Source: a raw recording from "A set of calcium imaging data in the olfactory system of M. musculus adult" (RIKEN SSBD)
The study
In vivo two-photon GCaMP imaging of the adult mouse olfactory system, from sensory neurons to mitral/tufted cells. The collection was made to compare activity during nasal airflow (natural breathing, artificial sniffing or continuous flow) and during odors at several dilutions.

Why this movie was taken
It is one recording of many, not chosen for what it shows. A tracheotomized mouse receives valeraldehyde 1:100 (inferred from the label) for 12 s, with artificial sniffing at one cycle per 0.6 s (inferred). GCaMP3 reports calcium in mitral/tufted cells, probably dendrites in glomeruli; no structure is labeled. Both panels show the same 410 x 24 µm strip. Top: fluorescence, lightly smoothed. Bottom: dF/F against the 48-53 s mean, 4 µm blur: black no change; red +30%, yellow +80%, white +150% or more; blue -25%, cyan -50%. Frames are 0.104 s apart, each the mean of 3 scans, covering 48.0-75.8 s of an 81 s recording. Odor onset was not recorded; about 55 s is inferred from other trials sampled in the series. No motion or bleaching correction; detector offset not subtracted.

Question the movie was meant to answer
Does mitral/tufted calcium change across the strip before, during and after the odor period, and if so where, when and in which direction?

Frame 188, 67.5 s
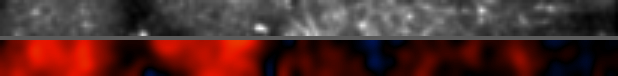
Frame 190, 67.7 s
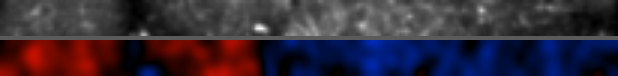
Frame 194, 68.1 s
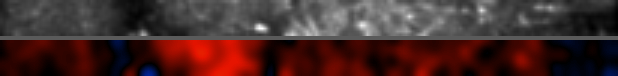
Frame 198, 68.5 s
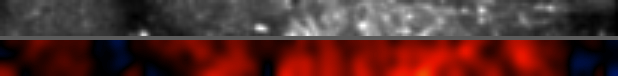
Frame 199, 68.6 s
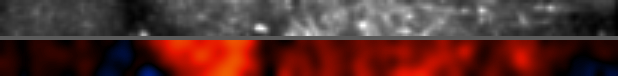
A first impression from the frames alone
The strongest glomerulus skips exactly one sniff when odor ends, then pulses again for seconds. Seen: after the 66.8 s pulse, mitral/tufted calcium falls without a break to about 11% by 67.8 s and misses the pulse due near 67.4 s. It then pulses at 68.1 s (about 23%), 68.7 s (about 35%) and 69.2 s (about 32%). The textured neuropil crests in the missed cycle, so the sniff did occur. Simple odor washout should give monotonically shrinking pulses, not none, small, then larger. Inference: either a clean-air flush followed by odor leaving mucus or tubing, or a brief off-inhibition (or terminal depression) that vetoes one sniff. The earlier notes report the same skip in all four trials of this label, which also favors a repeatable delivery artifact. Post-odor aftereffects in the bulb are known; a single-sniff veto is the less expected part.

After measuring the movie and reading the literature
Odor glomerulus skips one sniff, then pulses again
When a strong odor ends, the most active odor-processing spot in this strip of mouse olfactory bulb misses exactly one artificial sniff and then pulses weakly with each sniff for about six seconds, in 4 of 4 repeats; leftover odor probably drives the later pulses, and whether clean air, tired nose cells or the brain makes the gap was not tested.

What could not be tested comes first: there is no odor trace, sensory-neuron movie, other dilution or re-timed valve here, so the cause of this event is inferred.

What is seen is firm. When valeraldehyde stops, the strongest glomerulus in this strip (G2) does not fade pulse by pulse. It goes silent for one artificial sniff, then pulses again, in 4 of 4 trials of one condition. In the main movie G2 falls from 196% to 19% after the 66.84 s peak, then peaks at 50, 75, 69, 55 and 51%. The neuropil crest is normal in the missing cycle. Across trials the rise is zero in that cycle, 26-33% in the next and 42-78% in the one after. Among 30 consecutive cycles per trial, it is the only one skipped.

The gap is not hidden by indicator decay: the missed window fits a single exponential, and an added return-sized pulse would have shown, least clearly in trial 13. Averaging three scans leaves nearly six frames per sniff, too fine to delete one. Duplicated frames, saturation and drift are negligible.

The later pulses trail the neuropil by 0.15-0.16 s, near the odor lag (0.12-0.13 s) and unlike the pre-odor lag (0.06-0.07 s). Residual odor is the natural driver, and post-odor transients in bulb imaging have been put down to incomplete clearance (PMC6597857).

The gap itself has three candidate causes. A clean-air flush (about 45%) fits the stereotypy, one valve time for all trials, and the neighboring glomerulus G1, which is also near-silent in that sniff in 3 of 4 trials and returns slightly larger in two. Against it, in trial 11 G1 still makes a reduced pulse in the skipped sniff and then shrinks steadily (746, 345, 247, 122), hinting that some odor remained. That is one trial and could be lingering transduction. The return size also follows sniff order rather than clock time, weakly (n=4). Adapted sensory neurons that ignore the reduced odor for one sniff come next (about 35%). A bulbar veto is less likely (about 15%): silent input would look the same, and suppressed mitral/tufted calcium nearly always accompanied reduced glutamate input elsewhere (PMC8059884).

What is left as new beyond PMC6597857 is the one-sniff gap before the return; decrement-sensitive cells (PMC6397952) are related. The likely source paper could not be opened and may plot this.

The decisive test is an odor detector at the nostril with terminals and dendrites imaged together at several dilutions.

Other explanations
1. Adapted sensory neurons plus residual odor, about 35%. After 12 s of strong odor the neurons feeding G2 ignore the reduced concentration for one sniff, then recover. For: none-small-larger-fading course in 4 of 4; G1 pulse in trial 11. Against: G1 also nearly silent in 3 of 4; no OSN recording, no dilution series.
2. Bulbar veto (off-inhibition, presynaptic or after-burst inhibition), about 15%. For: the skip is complete while N modulation continues. Against: silent input explains it equally; in PMC8059884 suppressive M/T calcium nearly always accompanies reduced glutamate; G1 near-silence in 3 of 4 would need the veto to be shared.
3. Airflow-driven pulses enhanced after odor, about 4%. For: N modulation is slightly larger after odor (15-17 against 12-13), and N rises 36-42% in the cycle after the skip. Against: lag matches odor.
4. Imaging artifact, below 1%: rejected by checks.

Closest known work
Nearest opened: PMC6597857 (Short and Wachowiak 2019; passages read): artificial inhalation and two-photon bulb imaging; small transients on the inhalations just after odor, attributed to incomplete clearance. Same: post-odor inhalation-locked pulses. Differs: 0.25 Hz inhalation; the passages read mention no skipped inhalation. Left as new: only the one-sniff gap before the return.
PMC13066794 (2026; passages read): persistent OFF responses in M/T glomerular dendrites, anticorrelated with ON, PID-verified. Differs: here the ON glomerulus itself comes back; awake, no forced sniff.
PMC6397952 (passages read): M/T cells encode concentration decrements sniff by sniff, mostly as reduced firing. Differs: steps between concentrations, spikes.
PMC3578271 (passages read): OFF responses in juxtaglomerular cells; not sniff resolved.
PMC8059884 (passages read): diverse offset dynamics of glutamate drive.
PMC8046925 (passages read): review of OSN calcium-dependent adaptation.
PMC3761593 and PMC3098702: tried, not in the open collection; leads only.

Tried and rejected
Decay masking: pulse injection and exponential-plus-pulse fits. Neuropil or motion bleed-through: lag differs from N. Sub-glomerular dilution: skip uniform across five columns. Chance: one skip in 30 cycles per trial, always at the same one. Glomerulus specificity (my first reading): not supported, since G1 is near-silent in the same sniff in 3 of 4 trials. Loss of the basal airflow pulse in G2: not claimed, the pre-odor estimate was too noisy (SD as large as the mean). The pulse-model fit to N was unstable and not used. Assigning the trial 11 G1 pulse to the skipped sniff rests on its usual lag of 0.4-0.5 s and on G1 starting after G2 at odor onset; G1 also has slow drive between sniffs there (trough 112).

